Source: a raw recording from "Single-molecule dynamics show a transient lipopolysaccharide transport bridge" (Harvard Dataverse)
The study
The authors label one subunit of the machine (LptA, B, C, D or E) with a dye and film single molecules in bacteria (inferred to be live Escherichia coli). By general knowledge, these proteins carry LPS from the inner to the outer membrane. Other recordings change LptC or inhibit LpxC, with controls.

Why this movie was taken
It is one of many recordings made to measure how long spots last; faster recordings were used for tracking. The cells are untreated, with no stimulus during the movie. Single grey panel: labelled LptB, the cytoplasmic ATPase of the inner-membrane complex (tag and dye unknown). TIRF lights only the side of each cell next to the coverslip; cell outlines are not shown. 150 frames, 0.50 s apart, 0 to 74.8 s, the start of a 200 s recording. The view is a spot-rich 30.7 µm crop, 0.080 µm per pixel, smoothed and background-subtracted, with fixed contrast and no bleach or drift correction. Spots can also vanish by bleaching, blinking or leaving the lit zone; some may be dye stuck to the glass.

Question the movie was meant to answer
How long do individual LptB spots stay visible in one place, and do they move, appear or disappear?

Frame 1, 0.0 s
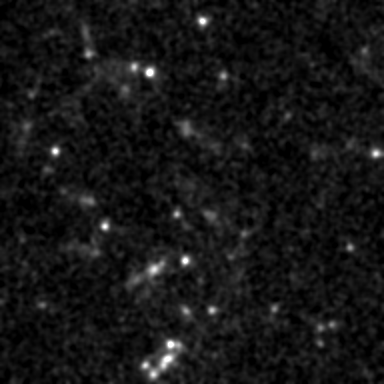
LptB is the ATPase that powers LPS export. From other work, two LptB copies sit under the inner membrane, bound to LptF and LptG, and their ATP cycle lifts LPS out of that membrane. LPS then moves through LptC and a periplasmic bridge of LptA to LptD/LptE, which inserts it into the outer membrane. A complex linked to the outer membrane should hardly move, while an unlinked one should drift within the inner membrane and LptB outside a complex could diffuse through the cytoplasm. The recording asks how long LptB stays in place, and so perhaps how long a bridge lasts.

At the start, labelled LptB is sparse and uneven. About two dozen compact spots stand out, which suggests molecules or small assemblies held nearly still during the exposure. Several bright ones crowd into a group about 3 µm long, roughly the size of one or two E. coli cells, though no outlines confirm this. Fainter, elongated haze elsewhere probably comes from LptB moving during the exposure or lying deeper in the cell. Brightness differs widely, perhaps through copy number or depth in the TIRF field. Isolated spots could also be dye on the glass, and one frame cannot show dwell time or motion.

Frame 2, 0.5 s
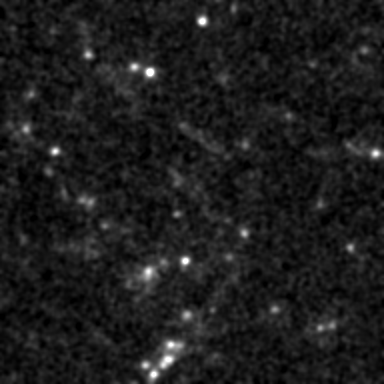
LptB already seems to fall into two populations, one held in place and one mobile. Most of the brightest spots, including those in the crowded group, keep their positions to within a fraction of a micrometre over half a second. Free diffusion in the inner membrane would probably have displaced or smeared them, so these molecules are restrained, as a bridged complex would be, although stuck dye would look the same.

The hazy signal rearranges instead. One elongated patch contracts toward a compact spot with its peak about 0.5 µm away, and another diffuse patch becomes a thin streak nearly 4 µm long. LptB is probably moving along cell surfaces there, which supports the earlier reading of the haze, but two frames cannot link individual molecules.

Three compact spots dim sharply, leaving faint signal in place, while another brightens where there was only weak signal. Unbinding and capture could do this, but so could bleaching, blinking or depth changes.

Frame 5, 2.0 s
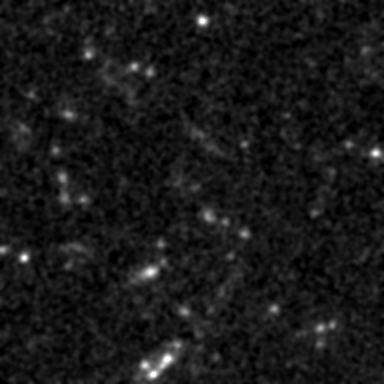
LptB is both being held for seconds and exchanging between visible states. Two of the brightest isolated spots and most of the crowded group have now stayed put for 2 s, far more confined than a freely diffusing membrane protein should be, although the isolated ones could still be stuck dye.

Several stationary spots lose signal abruptly. One drops to a fainter spot in the same place by 1.0 s and another by 1.5 s, while a third dims by 1.0 s and is gone by 2.0 s. Because each complex holds two LptB copies, partial drops could mean one of two labels bleached, or one molecule left a cluster; these data cannot decide.

The opposite also occurs: a spot emerges from faint signal at 1.5 s and is compact and bright at 2.0 s, probably LptB arriving and being captured. In one rod-like patch, bright peaks shift by about half a micrometre between frames while staying inside it, supporting mobile LptB confined to a single cell.

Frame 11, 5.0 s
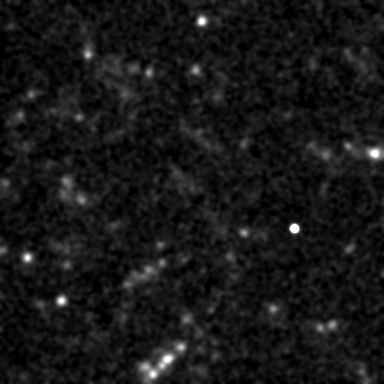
LptB complexes keep splitting into long-held and short-lived states: most of the crowded group and two bright spots have now stayed in place for 5 s. One of those two repeatedly shares a short streak of mobile signal with a neighbour, which favours LptB in a cell over dye on glass, whereas the other has no such company.

The spot that lost about half its signal by 1.0 s keeps that level until 4.5 s and is gone at 5.0 s. Two similar steps would fit two labels, perhaps the two LptB copies of one complex, bleaching or leaving in turn. In the rod-like patch, LptB loses its bright peak by 3.5 s, after a brief re-brightening at 3.0 s, leaving diffuse, shifting signal along about 3.5 µm; bleaching or release back to diffusion would both fit.

Elsewhere LptB probably becomes captured: one spot appears at 3.5 s and another at 4.5 s, both still present. The spot captured at 2.0 s fades at 4.0 s and returns at 4.5 s about 0.3 µm away, so blinking, or replacement by another molecule, can distort an apparent dwell time. The exceptionally bright newcomer at 5.0 s may be a contaminant or detector hit rather than LptB.

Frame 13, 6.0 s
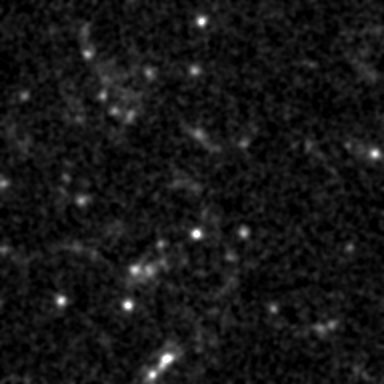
LptB keeps turning over between held and mobile states, and the crowded group now loses held molecules in steps. Of its roughly five peaks, one flank is lost by 5.5 s and another by 6.0 s, leaving the two brightest in place. Separate losses would fit individual bleaching or unbinding better than the whole assembly drifting out of the lit zone. A bright spot elsewhere dims at 5.5 s and is gone by 6.0 s.

Two bright, compact spots appear at 5.5 s and hold position to 6.0 s, probably LptB being captured, although dye recovering from a dark state or landing on the glass would look the same.

In the rod-like patch, LptB signal gathers toward one part by 5.5 s, then resolves into two peaks about 1 µm apart, consistent with mobile molecules slowing or being caught within a cell. The exceptionally bright newcomer lasted one frame, which favours an artefact or passing contaminant over bridged LptB.

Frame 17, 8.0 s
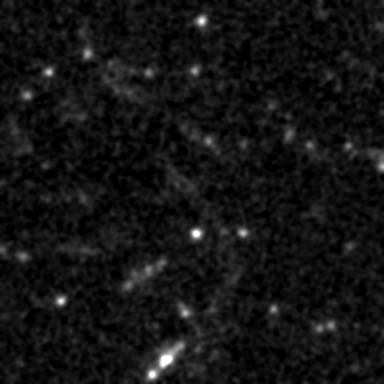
LptB keeps cycling between confined and mobile states, and the mobile fraction now outlines probable cell bodies. The group with two peaks about 1 µm apart at 6.0 s loses them gradually, and by 8.0 s its signal forms a straight, beaded band about 4 µm long. This fits molecules redistributing within one cell better than simple bleaching. Three neighbouring peaks elsewhere give way to haze by 6.5 s, so they were probably only briefly slowed.

Held LptB behaves differently. The brightest pair and several isolated spots stay in place throughout, while one bright isolated spot keeps its position to 7.5 s and is gone at 8.0 s, leaving unbinding or single-step bleaching open. The long-held spot with the streak, at the right edge, collapses into haze at 6.5 s. At 7.0 and 7.5 s signal is back there while a second spot lights about 1.2 µm away, and only the second remains by 8.0 s. Both were lit together, so a new capture from that cell's mobile pool fits better than one complex shifting.

Shorter stops also occur: a spot beside a long-held one lasts from 6.5 to 7.0 s, and another sits still at 7.0 and 7.5 s. An elongated spot 2.3 µm from the latter's site at 8.0 s could be the same molecule released, or a different one. A new compact spot at 7.5 s persists, a possible capture.

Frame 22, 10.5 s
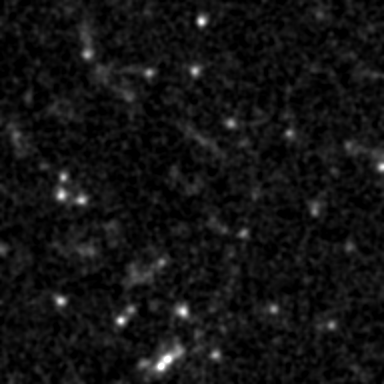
LptB is being captured and lost site by site while other complexes hold. Three compact spots build up within about 2 µm where there had been only haze: one by 8.5 s, the second strong by 9.0 s, the third by 10.0 s. Staggered arrivals suggest separate captures, probably from one cell's mobile pool, rather than an assembly arriving whole.

Losses are just as piecemeal. The bright isolated spot near the middle vanishes by 8.5 s; two held neighbours disappear by 10.0 and 10.5 s; the crowded group loses the outer member of its brightest pair by 9.0 s. Bleaching or unbinding fits each. The beaded band loosens into a broader patch, but one end keeps its spot, so held and mobile LptB probably share that cell.

One site goes dark at 9.0 and 9.5 s and is back by 10.0 s, so blinking or recapture can split a dwell. Another spot is bright only at 9.0 s. A bright one appears at 10.0 s about 1.2 µm from it, with a weaker companion about 0.4 µm from the first position. These could be new captures or the same molecule moved.

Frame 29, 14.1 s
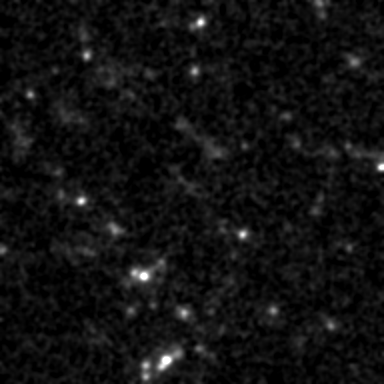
LptB is again released or lost one site at a time, and the recent trio now gives a rough scale for short holding. All three members stay in place through 12.6 s, but two have faded to weak haze by 13.1 s while the third remains bright. Those two dwells lasted about 4 s and 3 s. The loss of one isolated spot by 12.0 s, and of the brighter member of a close pair by 12.6 s, fits the same pattern. Bleaching could still end any of them, but several other sites keep their LptB throughout.

The loosened band shows how briefly LptB can pause. A compact peak forms at 11.5 s, reverts to haze by 12.0 s, and a brighter double peak appears at 14.1 s about 0.5 µm away, while the band's end spot persists. This probably reflects mobile molecules slowing or meeting within one cell, not a lasting bridge. In another hazy cell-sized patch, LptB stops only from 12.6 to 13.6 s.

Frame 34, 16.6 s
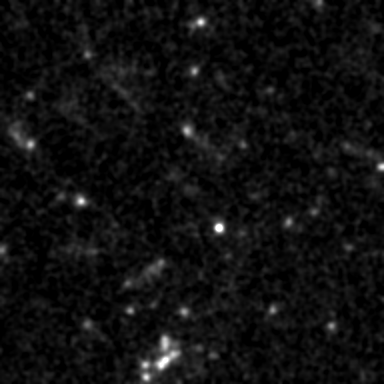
LptB keeps alternating between brief stops and motion while a separate set of complexes holds. In the loosened band, the bright double peak is gone by 14.6 s, leaving haze about 4 µm long. A peak re-forms at 15.6 s within roughly 0.4 µm of the old site, lasts to 16.1 s and is haze again by 16.6 s. Mobile molecules briefly slowing or meeting in one cell would explain this, and the persistent end spot shows that not all its LptB is moving.

A bright isolated spot fades at 15.1 s and is nearly gone at 15.6 s, just as a brighter one appears about 2 µm away and then stays put. One molecule could have released and been recaptured, but bleaching plus an unrelated arrival fits equally well. Another site holds a spot from 14.6 to 16.1 s, then loses it.

The crowded group gains a flank peak by 16.6 s, weakly visible at 16.1 s, so LptB may be joining as well as leaving it. Many isolated sites remain occupied.

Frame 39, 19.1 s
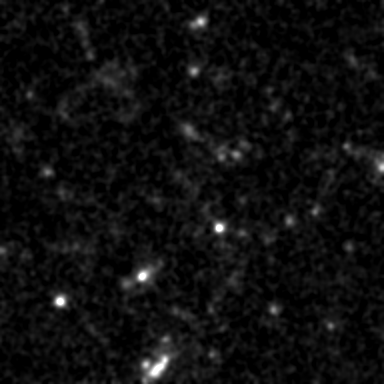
LptB goes on pausing and moving within cells while a separate set of sites stays occupied. In the loosened band, LptB is beaded haze until a compact peak forms at 18.1 s, brightens by 18.6 s and is still in place at 19.1 s. That is already 1 s without visible drift, so capture is likelier here than for the earlier wandering peaks. Haze and the end spot remain around it, so the cell probably still has a mobile pool.

The reverse happens near the middle: a spot held for about 1.5 s gives way by 18.1 s to a streak about 4 µm long, and small peaks lie near its far end at 19.1 s. Release along the membrane would explain this better than bleaching alone. Two neighbouring peaks elsewhere dissolve similarly after 17.1 s.

One bright isolated spot vanishes by 17.1 s, and the crowded group's upper flank peak drops sharply by 17.6 s; either could be unbinding or bleaching. The very bright arrival at 19.1 s lands within about 0.1 µm of a site that held an equally bright spot until 11.5 s. Either that place was re-occupied after more than 7 s, or a stuck or long-dark dye relit.

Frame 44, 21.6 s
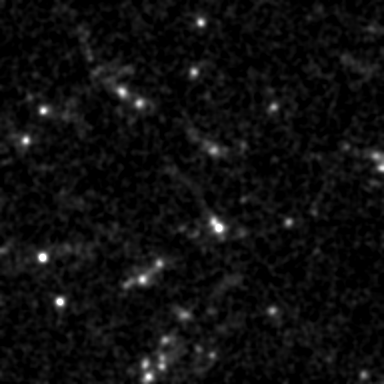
LptB is probably being caught at several new sites from pools that were diffuse moments earlier. Compact spots appear at four sites at 21.1 s, up to 15 µm apart, and hold to 21.6 s. Most form in or beside haze, and a fifth joins one of them about 1.6 µm away at 21.6 s. Neighbouring held spots do not brighten together, so a focus shift is an unlikely cause, though dye recovery is possible.

Short stops continue: of two spots present from 19.6 s, one is gone and the other down to weak signal by 21.1 s, giving dwells of only 1 to 1.5 s. The loosened band's peak lasts 3.5 s in all, supporting capture, then dims as flanking peaks sharpen. In the crowded group, the brightest elongated signal breaks up from 20.1 s into several weaker peaks, consistent with partial loss and redistribution of LptB. The brightest isolated sites stay occupied, and one near the middle gains a close neighbour by 21.1 s.

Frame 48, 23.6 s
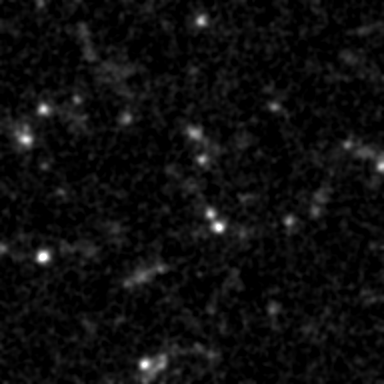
Two of the five apparent captures at 21 s turn out to be brief stops, while the other three stay bright. Of the two new spots 1.6 µm apart beside haze, the later one dims by 22.1 s and both are reduced to haze by 22.6 s, giving dwells of about 1 s. In the rod-like cell below the middle, LptB loses its central peak by 22.1 s as one end brightens. That end then fades until haze fills about 3.4 µm at 23.6 s, as expected if molecules shift between short stops and diffusion.

Near the middle, LptB does the reverse: a streak at 22.1 s resolves into two compact spots, one held since 22.6 s. The brightest spot there stays put while its neighbour fades, then re-forms about 0.5 µm farther away, suggesting movement or replacement.

The bright spot that arrived at 19.1 s dims slightly, then is gone at 23.6 s, so bleaching or unbinding is possible. Because spots broaden together after 22.1 s, slight defocus could explain gradual dimming. The crowded group loses more flank peaks but keeps one bright site.

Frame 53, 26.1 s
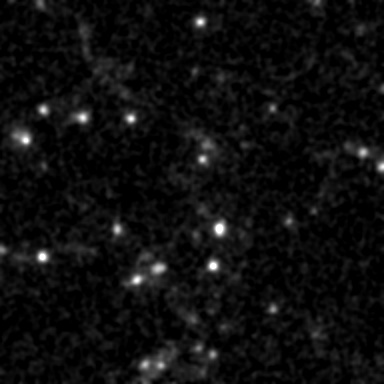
LptB keeps switching between diffusion and brief stops, most clearly in the rod-like cell. Its haze gathers into one bright spot at 24.1 s that holds through 24.6 s, spreads out again by 25.1 s, stretches into a streak at 25.6 s and resolves into two peaks about 1.8 µm apart at 26.1 s. Mobile molecules repeatedly slowing at different sites would explain this; bleaching alone would not restore the peaks.

Near the middle, one member of a close pair fades from 24.6 s and is gone by 26.1 s while its brighter neighbour stays put, so a general focus change is unlikely. Farther up, LptB leaves a compact spot by 24.1 s and shifts as haze and streaks beside another that remains held, so bound and mobile molecules probably share that cell.

A spot faint at 24.6 s is bright from 25.1 s and still in place, a possible capture. Another lasts only from 25.1 to 25.6 s. A very bright one seen only at 25.1 s could be a very short stop, a blink or an artefact.

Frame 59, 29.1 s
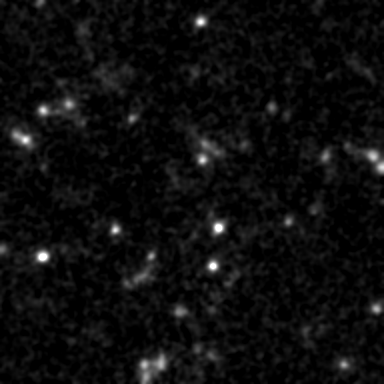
LptB moves between stopped and diffusing states within seconds, with one probable cell showing both at once. In the upper-middle pair, one spot stays put while its neighbour, only about 1 µm away, brightens at 26.6 and 27.1 s, fades, then gives way to a streak by 28.1 s. Brief slowing of a mobile molecule explains this better than bleaching, and the steady companion argues against defocus. The rod-like cell repeats the cycle: its two peaks blur by 26.6 s, a different site peaks at 27.1 s, and beaded haze returns.

A spot left of the middle disappears at 27.1 s but is back within about 0.2 µm by 27.6 s, so blinking is likelier than prompt replacement.

Two LptB spots about 4 µm apart, both flaring at 26.1 s, lose about half their signal by 26.6 s. One simply returns to the steady level it had before the flare, as if a second molecule had stopped there for a single frame. The other fades over about 2 s, and a spot about 1.5 µm away from 28.6 s could be its molecule recaptured or an unrelated one. The four brightest isolated sites persist, whether through long-lived complexes or stuck dye.

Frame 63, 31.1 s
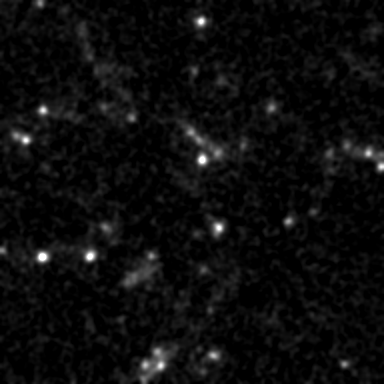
LptB is leaving held sites in single steps while mobile molecules keep sampling new ones. One of the brightest isolated spots, just below the middle, vanishes between 29.1 and 29.6 s and does not relight, while its equally bright neighbour remains. Such an abrupt local loss fits one bleaching or unbinding event, or bleaching of stuck dye, better than defocus. A spot by the edge dims at 30.6 s and is gone by 31.1 s.

Another spot holds until 29.6 s, then leaves only faint haze as a new one appears about 3 µm away at 30.1 s, brightens and stays put. Release and recapture, or bleaching plus an unrelated arrival, would both fit.

In the rod-like cell, LptB forms a bright peak only at 30.1 s, probably a brief stop, while its end spot persists. In the upper-middle pair, one spot stays fixed as nearby mobile signal gathers at 30.6 s, then spreads into a beaded streak about 4 µm long at 31.1 s. Held and diffusing LptB thus probably still share that cell.

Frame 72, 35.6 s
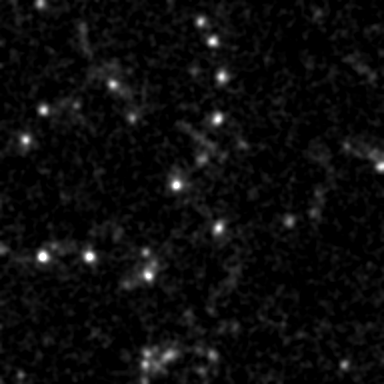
LptB is being captured at several sites while one long-held complex is lost. The held member of the upper-middle pair stays bright to 35.1 s, then drops to a weak remnant at 35.6 s, just as a bright spot appears about 3 µm away. Release and recapture would fit, but so would bleaching plus an unrelated arrival. The remnant could be one of several labels left behind, or mobile LptB from the streak beside it, which persists, so that cell probably keeps a mobile pool.

New spots nearby hold from 34.1 and 35.1 s, and a third is seen only at 35.6 s. In the rod-like cell, LptB peaks at 32.1 s, spreads into haze, then peaks again by 34.1 s within about 0.2 µm of the same place. That hints at a preferred holding site, though chance or blinking is possible.

A very bright upper-left stop is gone by 33.1 s, and two isolated spots elsewhere disappear by 33.1 and 35.1 s. The bright pair at lower left remains, whether bridged or stuck dye.

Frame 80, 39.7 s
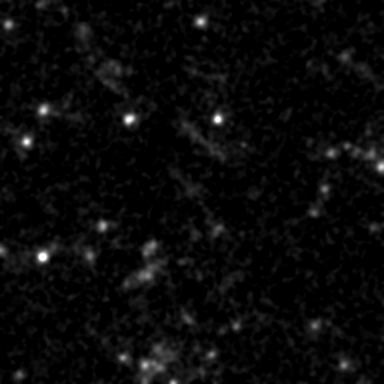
LptB is leaving held sites faster than new ones fill, and the manner of loss differs. One bright central spot weakens by 37.1 s and becomes a faint streak from 37.7 s, which fits release into the membrane better than bleaching alone. By contrast, one of the lower-left pair falls from 36.1 to 37.1 s, then keeps a steady remnant of about a third of its signal or less. Loss of one of two equal labels would leave half, so more than two labels, labels of unequal brightness or haze from the same cell fits better; its partner is unchanged, so defocus is unlikely. Two other bright spots disappear by 36.1 and 37.1 s, and a third by 39.2 s, by unbinding or bleaching.

In the rod-like cell, LptB holds its peak through 39.2 s, then spreads into haze at 39.7 s. This stop of about 5 s supports a real holding site there.

Upper left, LptB leaves a spot for haze by 36.1 s, and a dim site about 3 µm away brightens by 37.1 s and stays bright, possibly through recapture. Another newcomer persists from 37.7 s, but the very bright one at 38.2 s is gone by 39.2 s.

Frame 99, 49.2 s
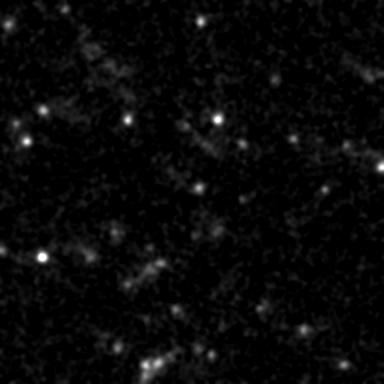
LptB capture now roughly balances loss, while a held population persists. Near the middle, LptB forms a compact spot inside a hazy streak by 44.7 s and is still there at 49.2 s, a likely capture from that cell's mobile pool. Nearby, a much brighter spot is seen only at 46.2 s, so it could be a very short stop, a blink or an artefact.

Another LptB spot is displaced about 1 µm by 41.2 s, then holds its new place to 49.2 s, suggesting release and recapture or replacement.

In the rod-like cell, LptB mostly keeps diffusing along about 3.5 µm, but it gathers into one very bright peak at 44.7 and 45.2 s, then spreads again by 46.2 s. This stop lies roughly 0.5 µm from the cell's previous held peak, so LptB can slow at more than one place there. A flanking spot is lost by 42.7 s and relights at 45.2 s, through blinking or re-occupancy.

At least five bright sites, including the lower-left one, stay occupied. One upper-left site elongates as mobile signal joins it around 44 to 46 s, favouring LptB in a cell over stuck dye.

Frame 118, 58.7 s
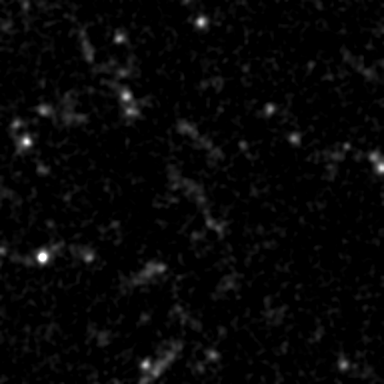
LptB is now mostly leaving held sites, and in several places it probably returns to the mobile pool. The spot captured near the middle at 44.7 s is bright to 53.2 s, weak at 53.7 s and gone by 54.2 s, a dwell of about 9 s, and its cell then shows only haze and a shifting peak. A long-held spot farther up stays until 56.7 s, then gives way to two peaks about 0.9 and 2 µm away by 58.7 s, which favours release and movement over bleaching alone. The brightest central spot instead disappears by 50.7 s without an obvious successor nearby.

The crowded group loses one of its two peaks by 55.2 s, and a streak now lies beside the survivor, so held and mobile LptB probably coexist there. The rod-like cell briefly shows two bright peaks at 50.7 s, and a very bright spot left of the middle lasts only from 54.7 to 55.2 s.

New LptB spots persist from 57.2 s at two sites, whereas one that arrived at 52.7 s is lost after 57.7 s, a dwell of about 5 s. The bright lower-left and top sites remain occupied, through long-lived complexes or stuck dye.

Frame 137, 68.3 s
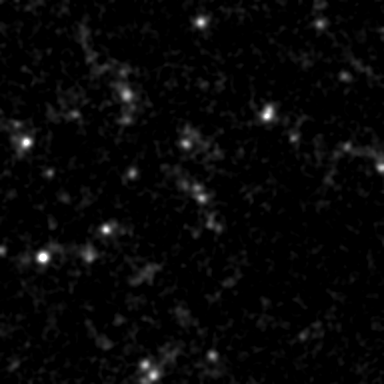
LptB is being captured at new sites about as fast as it is lost, and two completed new dwells last about 4.5 and 7 s. An isolated upper-middle spot is bright from 59.7 to 64.3 s and gone at 64.8 s; another holds from 60.7 to 67.3 s; two more, present from 59.7 and 61.2 s, are still in place. Bleaching could shorten any of these.

The upper-left pair dissolves into streaks by 61.7 s, a peak forms about 1.3 µm away from 65.8 to 67.3 s, and a bright spot is back at the first site at 67.8 s. Mobile LptB probably re-occupied it, though chance is possible. Another spot farther left lights at 63.3 s and wanders within about 0.9 µm for some 5 s, direct evidence of slow, confined movement. Beside the crowded group's surviving spot, a second peak about 1 µm away appears, fades by 65.3 s and returns, while the survivor stays.

Near the middle, two cell-length streaks remain mostly mobile, but in one LptB stops at a single place again and again from 61.7 to 64.8 s. A right-hand held spot brightens and elongates at 68.3 s, suggesting another molecule arriving beside it. The lower-left and top sites remain occupied.

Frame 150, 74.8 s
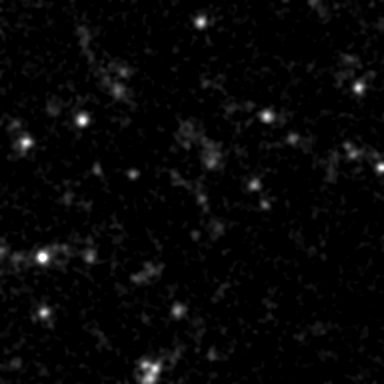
LptB ends this stretch much as it began, with brief stops, renewed captures and a small long-held set, though about a quarter fewer spots are visible per frame than at the start, as bleaching would predict. Several captures follow different courses. At upper left, two spots about 2 µm apart are lit at 70.3 s; one is gone by 73.8 s, while the other brightens and stays to 74.8 s despite shifts of about 0.3 to 0.5 µm. LptB also arrives at upper right by 72.8 s and at lower left by 73.8 s.

A held spot left of the middle vanishes between 70.8 and 71.3 s, by unbinding or bleaching. The central spot instead dissolves into cell-sized haze by 72.8 s, favouring release into the mobile pool.

The right-hand spot that looked elongated at 68.3 s nearly disappears by 69.8 s, then a bright one returns by 71.8 s. It sits about 0.5 µm from the original held position and within 0.2 µm of the 68.3 s newcomer, so the newcomer relighting, or another capture beside the old site, fits better than the original molecule blinking.

The lower-left, far-left, top and right-edge sites stay occupied, so dwells range from about a second to longer than this interval, although stuck dye could account for some.

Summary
From other work, LptB is the ATPase that powers LPS extraction from the inner membrane by LptFG, and LPS then crosses to LptD/E along an LptC–LptA bridge (PMC6744409). In this movie LptB behaves as a held population and a mobile one, often apparently in the same cell. Held LptB forms compact spots, while mobile LptB gives haze and streaks up to about 4 µm long, the size of a cell. A simple inner-membrane protein diffuses at about 0.4 µm²/s (PMC4276291), enough to move nearly 1 µm between frames, so the compact spots are restrained.

Molecules pass between these states throughout. Three spots gather from haze by 10.0 s and two are lost by 13.1 s. Of five spots that appear at 21.1 to 21.6 s, two are gone by 22.6 s while three stay for more than 35 s, and the rod-like cell gathers and spreads its signal repeatedly, including a stop of about 5 s ending at 39.7 s. New captures continue past 70 s, so bleaching has not exhausted visible LptB, although visible spots fall from about 22 to 16 per frame. A small set stays far longer: the top site is occupied in every frame, and lower-left and far-left sites from 21.1 to 74.8 s. The simplest reading is repeated brief binding beside a minority of long-lived complexes.

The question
Partly answered. LptB spots clearly appear, disappear and sometimes move. Visible dwells run from 0.5–1.5 s (19.6 to 21.1 s), through several seconds (8.5 to 12.6 s; 44.7 to 53.7 s), to more than 50 s. Spots lasting at least two frames average about 4 s here and in two other untreated LptB recordings, and about one in six lasts 5 s or more. Movement is best shown by spots becoming streaks (18.1, 37.7 and 72.8 s) and by one that wanders within 0.9 µm (63.3 to 68.3 s). The right-edge change at 7.0 s is not clear movement, because both sites are lit together before the first is lost.

The movie does not give true bridge lifetimes. Bleaching shortens dwells, blinking or re-occupancy splits them (9.0 to 10.0 s; 11.5 to 19.1 s), stuck dye may lengthen them, and the longest outlast this excerpt. Controls and counts over many cells are needed.

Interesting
1. LptB returns to the same places. Of 46 abrupt bright arrivals, 12 land within about 0.24 µm of an earlier, extinguished bright spot, against about 3 for positions shifted by 0.5 to 1 µm. Some places may be preferred docking sites, perhaps marked by LptD/E. Confidence is moderate that sites recur and low that they are docking sites, because long-dark or stuck dye could do the same. Two-colour imaging of LptB and LptD would test it.

2. Some spots turn into streaks, whereas others vanish within a frame or two. The first may be release into the membrane and the second mostly bleaching. Confidence is moderate for release and low for bleaching. In LptC recordings, stops outlasting 2.5 s last roughly 3 to 4 s more with or without dark gaps, which argues against bleaching dominating, but different days make this weak. Varying laser power and frame interval for LptB itself would decide.

3. One spot halves at 1.0 s, holds that level to 4.5 s and is gone at 5.0 s, as two labels would. These could be a complex's two LptB copies bleaching or leaving in turn. Confidence is low to moderate. The lower-left drop by 37.1 s is a poorer case, since only a third or less of a saturated signal remains. Step-size analysis against a monomeric standard, and the same analysis of LptC, would help.

